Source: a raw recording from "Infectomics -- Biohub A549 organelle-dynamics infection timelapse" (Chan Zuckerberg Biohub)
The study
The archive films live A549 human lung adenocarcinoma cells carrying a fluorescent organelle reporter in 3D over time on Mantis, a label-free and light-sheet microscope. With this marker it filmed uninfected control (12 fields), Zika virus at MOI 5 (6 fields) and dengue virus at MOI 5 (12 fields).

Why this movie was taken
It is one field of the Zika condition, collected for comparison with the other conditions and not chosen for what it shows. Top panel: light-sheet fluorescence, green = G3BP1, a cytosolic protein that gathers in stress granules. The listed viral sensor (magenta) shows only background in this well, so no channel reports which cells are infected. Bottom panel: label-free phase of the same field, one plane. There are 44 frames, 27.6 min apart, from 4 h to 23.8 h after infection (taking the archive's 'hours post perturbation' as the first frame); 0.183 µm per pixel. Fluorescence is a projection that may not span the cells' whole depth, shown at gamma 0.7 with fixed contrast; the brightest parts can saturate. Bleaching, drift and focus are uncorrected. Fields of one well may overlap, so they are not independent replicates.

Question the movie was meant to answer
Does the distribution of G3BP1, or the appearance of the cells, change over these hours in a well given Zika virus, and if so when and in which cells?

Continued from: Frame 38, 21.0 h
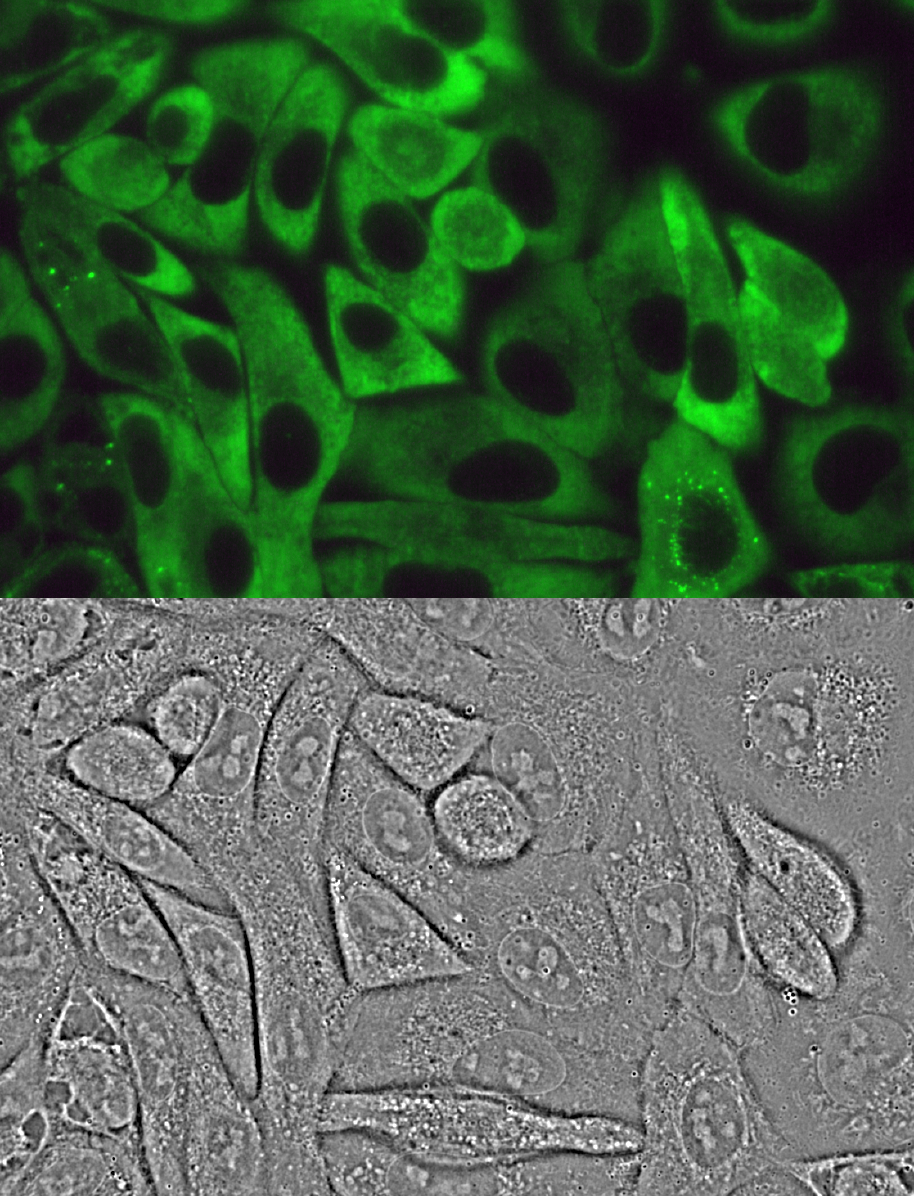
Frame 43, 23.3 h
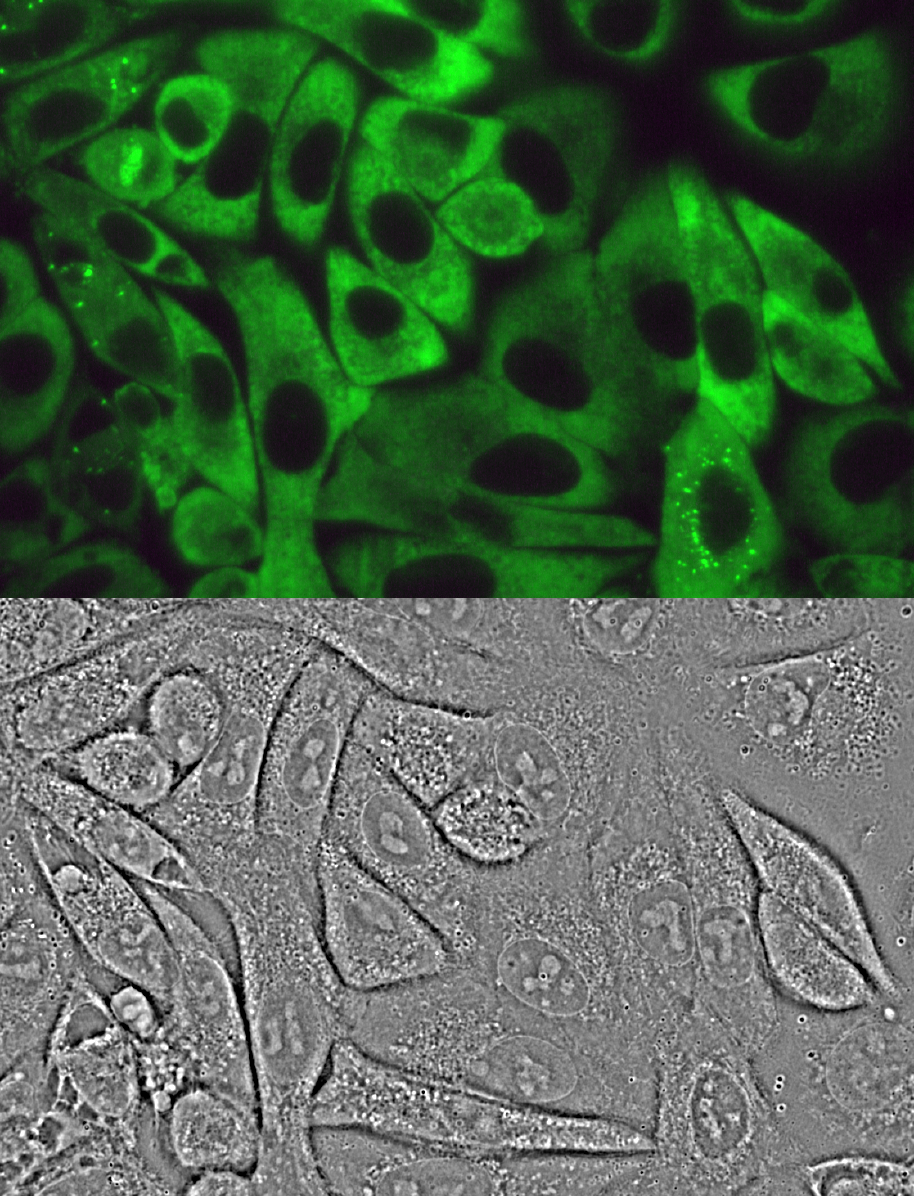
The first clear cell death now appears in this field, while division still continues next to it. The spread cell beside the vacuolated spindle cell, probably the one that had lost most of its foci, stays flat with nearly diffuse G3BP1 through 22.4 h. By 22.9 h it has collapsed into a cluster of G3BP1-containing blebs, which condense into fewer bodies by 23.3 h. Such abrupt fragmentation suggests apoptosis, where caspase-activated ROCK drives contraction, more than swelling paraptosis. Infection may be the cause but remains unconfirmed. The cell below loses its nuclear void by 22.4 h and is a smooth ball with a dim central patch at 22.9 h; by 23.3 h a second rounded body lies beside it at the field's edge, so it has most likely divided.

Stress granules recruit further cells: an upper-left corner cell shows foci by 21.5 h and the spread upper-left cell, transiently vacuolated at 21.0-21.5 h, by about 22.0 h. In the right-hand responder they persist and brighten. One daughter of the 20.1 h division gains fine foci beside its nucleus by 22.0-22.4 h, which give way to one bright patch by 22.9 h. The patch lies in granular cytoplasm next to the nucleus, so it is probably local G3BP1 accumulation. The narrow spindle cell above the first responder acquires a vacuole by 22.9 h. The vacuolated spindle cell survives, and many neighbours stay diffuse.

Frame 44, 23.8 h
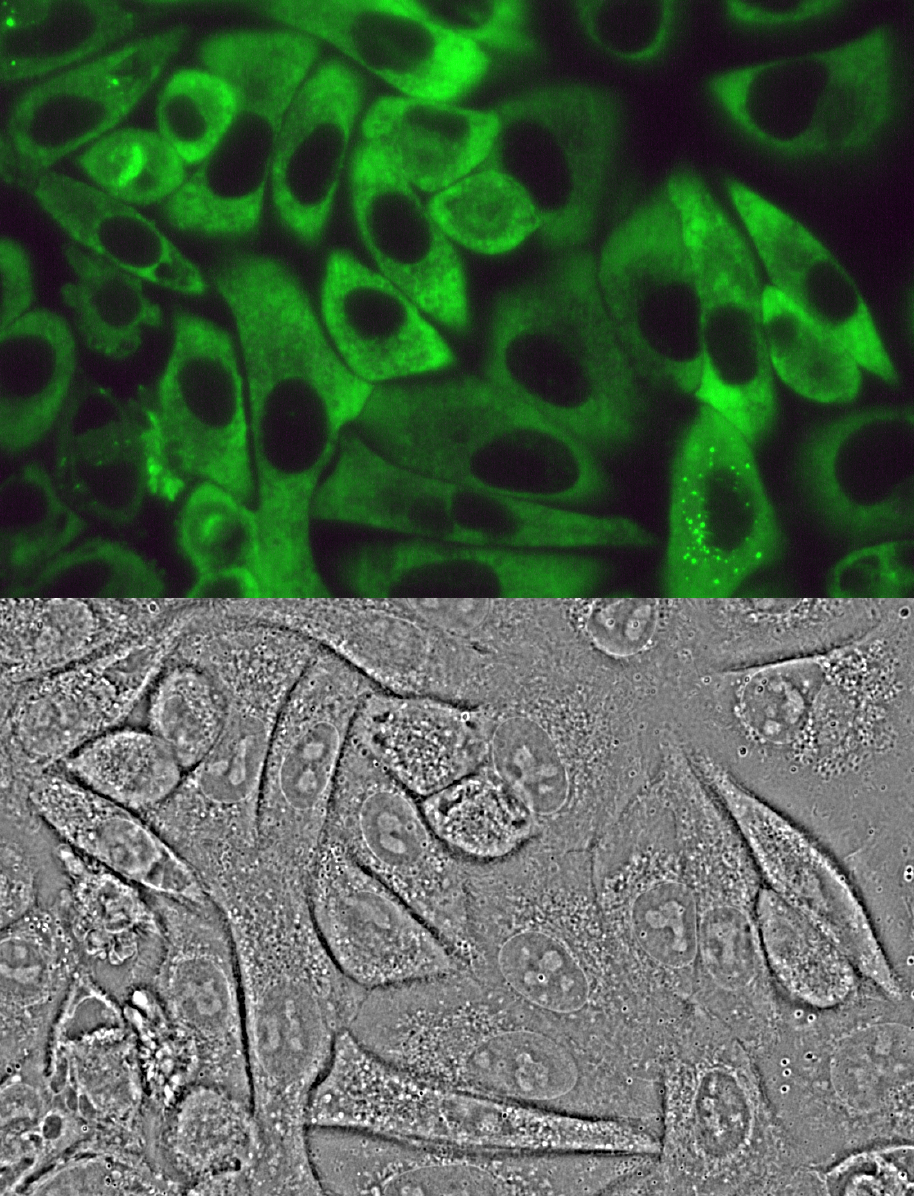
The first cell to form stress granules is now collapsing, about 7 h after its foci appeared. At 23.3 h it was a spread, vacuolated spindle with bright foci. By 23.8 h it has contracted into a ragged, blebbing body with dim, diffuse G3BP1 and no clear granules, so they probably dissolved, though some may lie outside the imaged depth. Its nucleus still excludes G3BP1, which argues against mitotic rounding and fits early apoptosis with the envelope still a barrier. Its already dead neighbour has shrunk to a strip of debris, while the vacuolated spindle cell between survives with fainter foci.

The two rounded bodies below, probably new daughters, again exclude G3BP1 from central voids, as expected when nuclei re-form. The bright crescent in the fully visible one is probably cytoplasm caught in a still-folded nucleus, much as in the first daughters at 5.8 h. The patch in the upper-left oval cell is different: it lies beside that cell's nucleus, is about twice as bright as the brightest cytoplasm there at 22.4 h, and persists, so a local accumulation or condensate of G3BP1 is likelier than a fold.

Granules persist in the right-hand responder but fade in the upper-left cell. The lower of the triangular cell's daughters has become coarsely vesicular since 22.9 h. Late, selective granule formation, vacuolation and death fit Zika infection without proving it.

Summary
G3BP1 is soluble in cytoplasm while translation runs. In other work, eIF2α phosphorylation releases mRNAs from ribosomes, and G3BP1 condenses with them into stress granules. From 4.0 to 16.0 h these A549 cells kept G3BP1 diffuse, migrated and divided, with a burst at 6.3-7.2 h. Mitotic G3BP1 entered nuclear space when the envelope opened and was excluded again as daughters rebuilt nuclei, so its dimming then was redistribution. At 16.4 h one spread cell on the left formed granules while its nucleus stayed intact; a neighbour followed by 17.8 h. By 19.2 h a separate cell on the right, which kept its foci to 23.8 h, and a dim spindle cell on the left had condensed G3BP1. Corner cells followed from about 20.1 and 21.5 h and an upper-left cell from about 22.0 h. Vacuolation appeared from about 18.7 h, mostly in left-hand cells but also in a lower right corner cell. One neighbour fragmented by 22.9 h, and the first responder was blebbing by 23.8 h. Most cells stayed diffuse, and division continued late: one cell divided at 20.1 h and another most likely by 23.3 h.

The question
Partly answered. G3BP1 distribution clearly changes, late and in a minority of cells: it is diffuse at 4.0, 7.2 and 11.8 h, granular in one left-hand cell at 16.4 h, and then in others by 17.8, 19.2, 20.1, 21.5 and about 22 h. Appearance changes more broadly, but the earlier rounding was mitotic; vacuolation from about 18.7 h and collapse at 22.9-23.8 h are the abnormal changes. Two other fields of the same Zika well also gain granules, from about 14.6-16 h. Two uninfected fields imaged on the same schedule show no comparable rise in foci and no comparable late blebbing collapse, which makes phototoxicity or spontaneous stress an unlikely sole cause. Each condition is one well, however, and the sensor identifies no infected cells, so the link to infection is by condition and not by cell. Diffuse cells may be uninfected, or infected with granules suppressed: in Huh7 cells at 24 h only about 10% of Zika-infected cells held TIA-1 granules, and Zika limited arsenite-induced ones (PMC6613768). Focus and projection depth limit confidence in faint foci.

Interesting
1. The first responder lost its foci as it collapsed, and its neighbour probably lost most of its own before fragmenting, whereas the right-hand cell kept its foci. Granule dissolution might precede death, through caspase activity or viral suppression. Confidence is low to moderate, with few cells. Test: image G3BP1 with caspase and viral-RNA reporters, with and without caspase or PKR inhibition.

2. One daughter of the 20.1 h division built a bright G3BP1 patch beside its nucleus: fine foci at 22.0-22.4 h, then one body about twice as bright as the earlier cytoplasmic maximum by 23.3 h. It is probably a large condensate or G3BP1 trapped in an organelle-rich zone, perhaps at viral replication membranes. Confidence is moderate that it is cytoplasmic, low on identity. The crescent in the lower rounded cell at 23.8 h is probably only a re-forming nucleus. Test: full-depth imaging with lamin, ER and double-stranded RNA markers, plus photobleaching recovery.

3. Several new daughters showed a rounded zone of intermediate G3BP1 beside the nucleus, which faded within hours (8.1-9.5 and 13.2-14.1 h). It may be clustered organelles excluding cytosol. Recurrence is fairly certain, identity is not. Test: ER, Golgi and lysosome markers through mitosis in uninfected cells.

